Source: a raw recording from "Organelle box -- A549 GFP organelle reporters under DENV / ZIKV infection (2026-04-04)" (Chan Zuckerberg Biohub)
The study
Live A549 human lung adenocarcinoma cells, each well carrying one GFP-tagged organelle marker, were imaged in 3D every 6 h on a spinning-disk confocal, either uninfected or infected with Dengue or Zika virus, with one well per condition for this marker.

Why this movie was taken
It is one of nine fields filmed in the Dengue well (D5) of the PEX3 line, part of a collection for comparing organelles between conditions; it was not chosen for what it shows. Left: GFP-PEX3, marking peroxisomes, a maximum projection that may not span the cells' whole depth, shown with gamma 0.7 and fixed contrast; the brightest parts can saturate. Right: label-free phase, one plane, same field. No channel reports which cells are infected. Five frames, at 0, 6, 12, 18 and 24 h after the first; filming began a few hours after virus was added, dose not given. Scale 0.352 µm per pixel. Cells can move, divide or detach unseen between frames. Bleaching, drift and focus are uncorrected. Fields of one well may overlap and are not independent replicates.

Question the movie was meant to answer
Do the amount, brightness or distribution of the peroxisome marker, or the cells' number and shape, change over 24 h in the Dengue well, and does any change differ from the uninfected and Zika wells?

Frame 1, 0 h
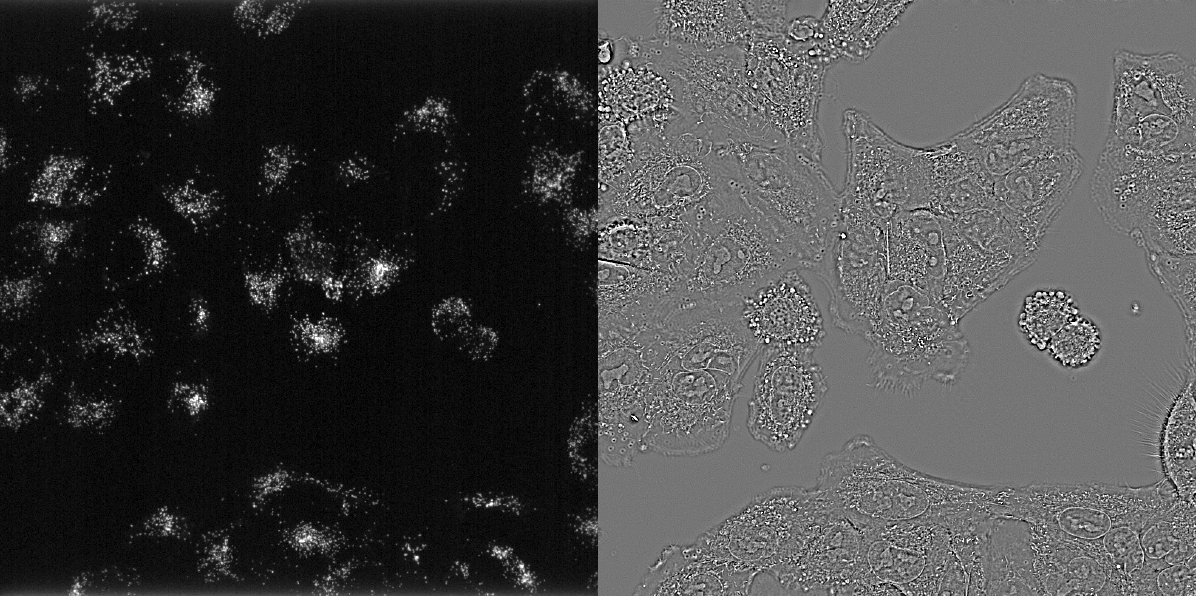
The peroxisomes of these A549 lung epithelial cells are discrete, numerous and mostly gathered beside the nucleus, so filming starts with an abundant peroxisome population. Peroxisomes oxidise very-long-chain fatty acids, help make ether lipids and break down hydrogen peroxide. PEX3 sits in their membrane and receives the shuttle PEX19, which delivers newly made membrane proteins. They also carry the antiviral adaptor MAVS, and in other work dengue and West Nile capsid proteins bind PEX19, with peroxisome loss and weaker interferon induction. The experiment asks whether anything similar appears here, though this well alone cannot separate infection from time in culture.

GFP-PEX3 puncta form dense clusters on one side of many nuclei, thin out toward the periphery and, in one lower cell, trail along an elongated band; this fits movement along microtubules from a perinuclear centre. Brightness varies between cells, which could reflect expression, cell thickness or peroxisome number.

Most cells are flat, spread and joined in islands, with distinct nuclei and fine protrusions at some free edges. A few are compact and granular, including a rounded pair that still holds separate puncta: probably recent daughters, or stressed cells detaching. Virus has been present for hours, so this is not a pre-infection baseline, and nothing shows which cells are infected.

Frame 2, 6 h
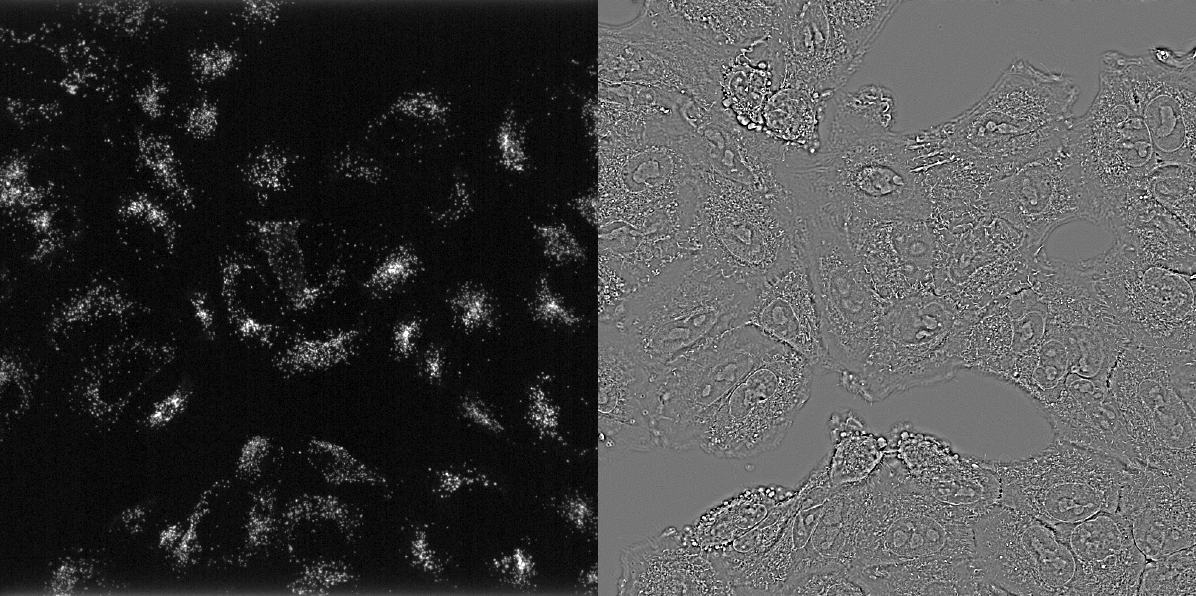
The cells have spread and joined into a more continuous sheet, while their peroxisomes remain abundant, with no sign of the loss that capsid-PEX19 binding might cause. The central and right-hand islands now meet across what was open ground, leaving a small round hole and a larger gap below. Migration and spreading, perhaps with division, probably closed the space; this is not a field in widespread collapse.

GFP-PEX3 puncta stay discrete. In several broad, flat cells they form looser arcs around the nucleus, whereas narrower cells keep tight clusters, so organelle layout seems to follow cell shape. One central cell has a faint haze between puncta, already present at 0 h; some PEX3 there may be outside peroxisomes, or out-of-focus puncta may blur together.

The rounded pair is gone and flat cells with clustered peroxisomes occupy its area, so respreading is plausible, but detachment is not excluded. The coarsely granular cell at the edge of the left-central island has likewise given way to a flat cell with a clear nucleus, whose small PEX3 cluster lies almost where the earlier one did. It is probably the same cell, so the compact, granular state may be reversible rather than a step towards death. Other compact, granular cells now sit at island edges. None of this can be assigned to dengue from this field.

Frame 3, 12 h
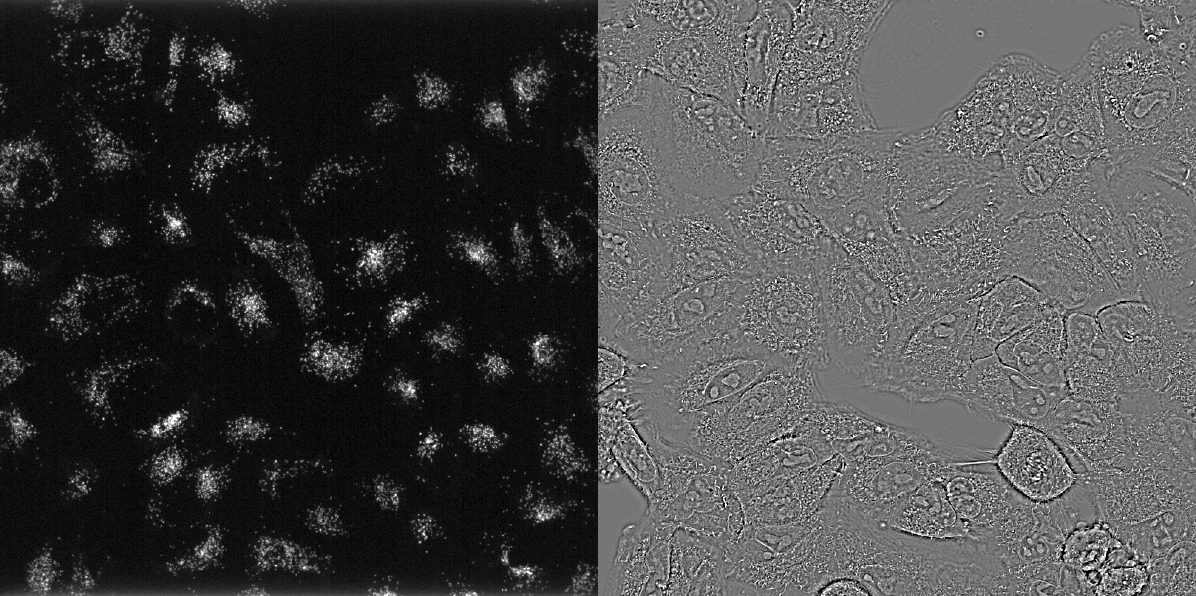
The cells have packed into a tighter sheet, and their peroxisomes persist as separate puncta, so there is still no field-wide loss. The small round hole has closed and the gap below has narrowed. More, smaller peroxisome clusters now fill the lower centre, and small cells with sharp shared borders crowd the right-centre; division, together with inward migration, probably supplies them. Many broad arcs have given way to compact clusters, as expected if crowding narrows cells and stacks organelles beside the nucleus, supporting the link with cell shape.

In one left-central cell, few puncta cap the nucleus while a faint ring surrounds it. PEX3 may partly sit in the nuclear envelope or ER, though out-of-focus signal could look similar.

Most earlier granular cells at the edges have flattened or left. A new rounded cell at the gap, tethered by a thin fibre, could be dividing or detaching; a granular clump at lower right looks more stressed. Neither identifies infection.

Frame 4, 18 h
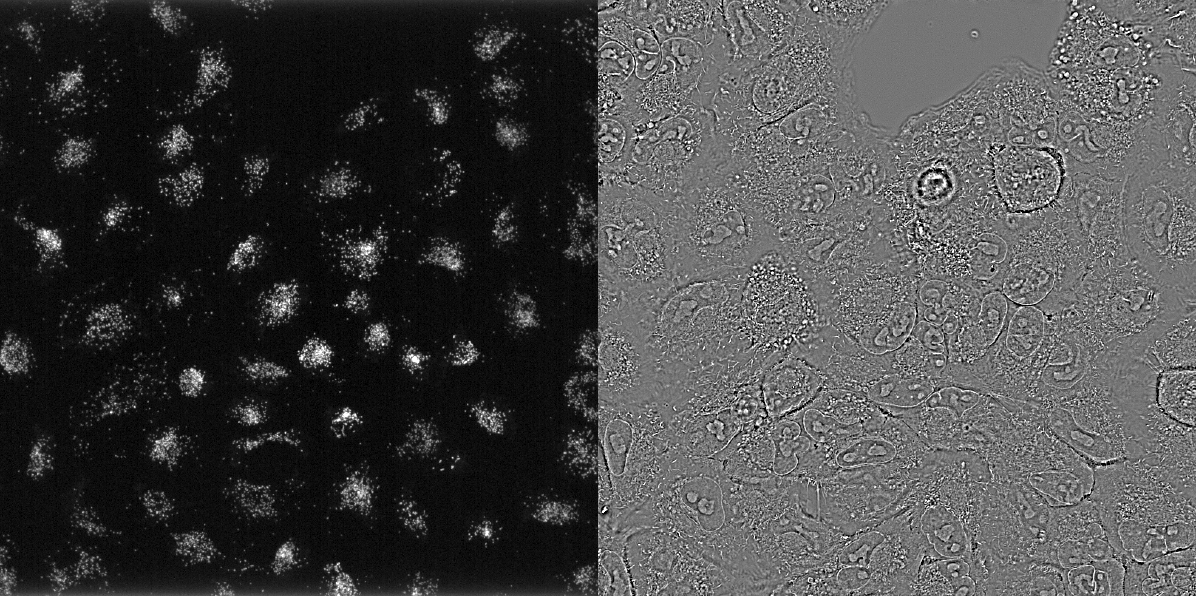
The cells have closed the central gap and now form an almost continuous sheet, with one opening left at the upper edge. Beside the closed gap, mostly just above it, small cells with closely spaced nuclei carry compact, nearly round PEX3 clusters; along the join itself, layouts are mixed, and one cell still holds a stretched arc. The long peroxisome band seen above the gap is no longer recognisable. This extends the crowding trend: cells with less room to spread probably hold their peroxisomes near the microtubule-organising centre. Puncta remain separate and abundant, so widespread peroxisome loss is still not evident, although loss in a few cells could be missed.

The rounded cell at the gap is gone, its fate unseen. A new rounded cell at upper right has sparse puncta spread along one side and shows no nuclear outline, only clumped bodies in its middle that are probably condensed chromosomes. That suits mitosis, when the perinuclear microtubule array is dismantled, though detachment is possible. Beside it, a small refractile body with granular debris is probably a dying cell.

The left-central cell that had a PEX3 cap and perinuclear ring at 12 h is probably the cell now filled there with coarse granules, perhaps vacuoles or lipid droplets. Its ring is no longer visible and its puncta form one small cluster. Similar granules fill a group at the top right. Infection, crowding or culture stress could each explain them.

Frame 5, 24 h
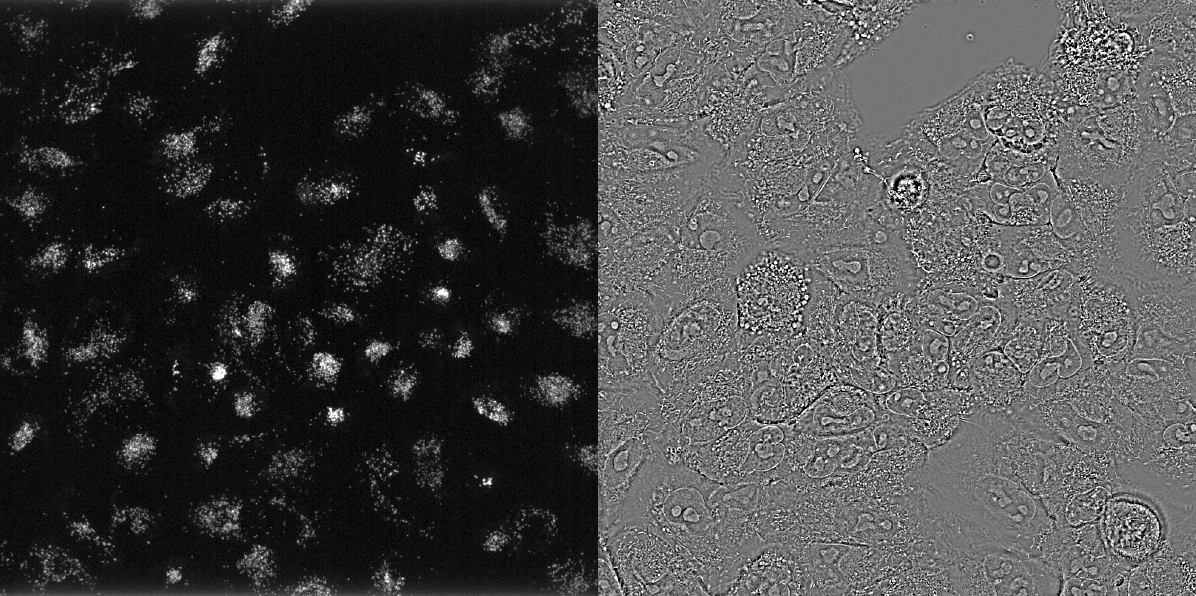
Most cells still hold abundant, separate peroxisomes, so this field shows no widespread loss by 24 h of filming. That is only a weak test of the capsid idea: peroxisome half-life is put at about 1.5 to 2 days [PMC3682127], Zika-infected cells were depleted when examined at 48 h [PMC6678468], and Zika capsid lowers peroxisome number even when it cannot bind PEX19 [PMC8874546]. Loss in a few cells remains possible. Layouts now diverge: a few cells have very tight, bright PEX3 clumps, probably densely packed organelles, while others have looser scatter. In the lower right, a broad, thin cell in a smoother stretch of the sheet carries dispersed puncta, again fitting the link with cell shape.

The upper-right rounded cell has been replaced by small neighbouring cells with two compact PEX3 clusters, which favours mitosis over detachment, although division was unseen. A new round cell at lower right has sparse, arc-like puncta and could be dividing or detaching. The refractile body persists, granular and tethered by a beaded thread, consistent with death.

The left-central granular cell is more compact and crowded with coarse granules, yet its PEX3 cluster stays small, so most granules are unlikely to be peroxisomes. Attribution to dengue still needs comparison with the uninfected and Zika wells.

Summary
Peroxisomes oxidise very-long-chain fatty acids, detoxify peroxide and carry the antiviral adaptor MAVS; in other work, microtubules position them and PEX3 with PEX19 builds their membrane. At 0 h these A549 cells sat in separated islands, with PEX3 puncta mostly gathered beside nuclei. By 6 h the cells had spread and joined the central and right-hand islands, and peroxisomes in broad cells formed loose arcs. At 12 h smaller cells crowded the right-centre and many PEX3 clusters were compact. By 18 h the central gap had closed, leaving one opening at the upper edge. Migration and probably division filled the space. At 24 h most cells kept separate puncta, some layouts were loose, and a few cells held intense, very tight clumps. Rounded or granular cells came and went, one granular cell apparently flattening and later becoming granular again, and one refractile body was probably dying. Overall, peroxisome layout followed cell shape, which suggests that crowding shaped it, although infection could also contribute.

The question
Partly. In this dengue-well field, open ground falls from about a third to 7% by 18 h and then holds, while cell-sized PEX3 clusters rise through 24 h, from roughly 40–55 to 70–80 depending on how touching clusters are split. Typical cluster radius rises slightly from 4.9 to 5.2 µm by 6 h, falls to 4.3 µm by 18 h and stays near 4.2 µm at 24 h, when the tightest clusters become tighter. Total marker signal rises as cells fill the field, but signal per cell-covered area drops only about 11%, so there is no field-wide loss; amount per cell was not measured, and saturation, bleaching or focus could hide modest changes.

Other fields give a limited comparison. Three uninfected fields also fill in, and their signal per covered area falls by 12–40%; one Zika field fills less and its signal barely changes. A second dengue field resembles this one. The two dengue fields end with tighter clusters (4.2–4.5 µm) than the uninfected (4.8–5.7 µm) or Zika (5.1 µm) fields, but they also hold the most cells, so crowding could explain it. No dengue-specific peroxisome loss is seen. A dengue effect is not established: infected cells are unmarked and each condition has one well. Published depletion was seen in Zika-infected cells at 48 h [PMC6678468], so later loss is not excluded.

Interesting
1. A few cells at 24 h, and some at 18 h, hold very tight, intense PEX3 clumps. They could be peroxisomes packed at the centrosome, PEX3 aggregates or peroxisomes being degraded; PEX3 overexpression clusters peroxisomes and triggers their autophagy in other mammalian cells [PMC8147788]. Bright, dense clusters also occur in uninfected fields, so brightness alone does not mark infection. Test with catalase or PMP70, LC3, lysosome and centrosome staining, plus dengue antigen.

2. Coarsely granular cells are present at 0 h, at island edges at 6 h and again at 18–24 h. One left-central position holds such a cell at 0 h, a flat cell at 6 h, a finely granular one at 12 h and coarse granules again at 18–24 h, always with a modest PEX3 signal; it is probably one cell, though 6 h gaps prevent proof. The granules are probably not peroxisomes; lipid droplets or vacuoles are candidates. Granular cells also occur in uninfected fields, so they are not specific to dengue. Test with neutral-lipid and lysosome dyes, dengue antigen and faster imaging.

3. One central cell at 0–6 h shows haze between puncta, and the left-central cell at 12 h shows a faint perinuclear ring before its coarse granules appear. Some PEX3 may sit in ER or nuclear envelope, perhaps through overexpression; blur could mimic this. An uninfected field contains a cell with stronger diffuse signal throughout, so haze does not require virus. Test with ER and lamin markers, full stacks and endogenous PEX3 staining.

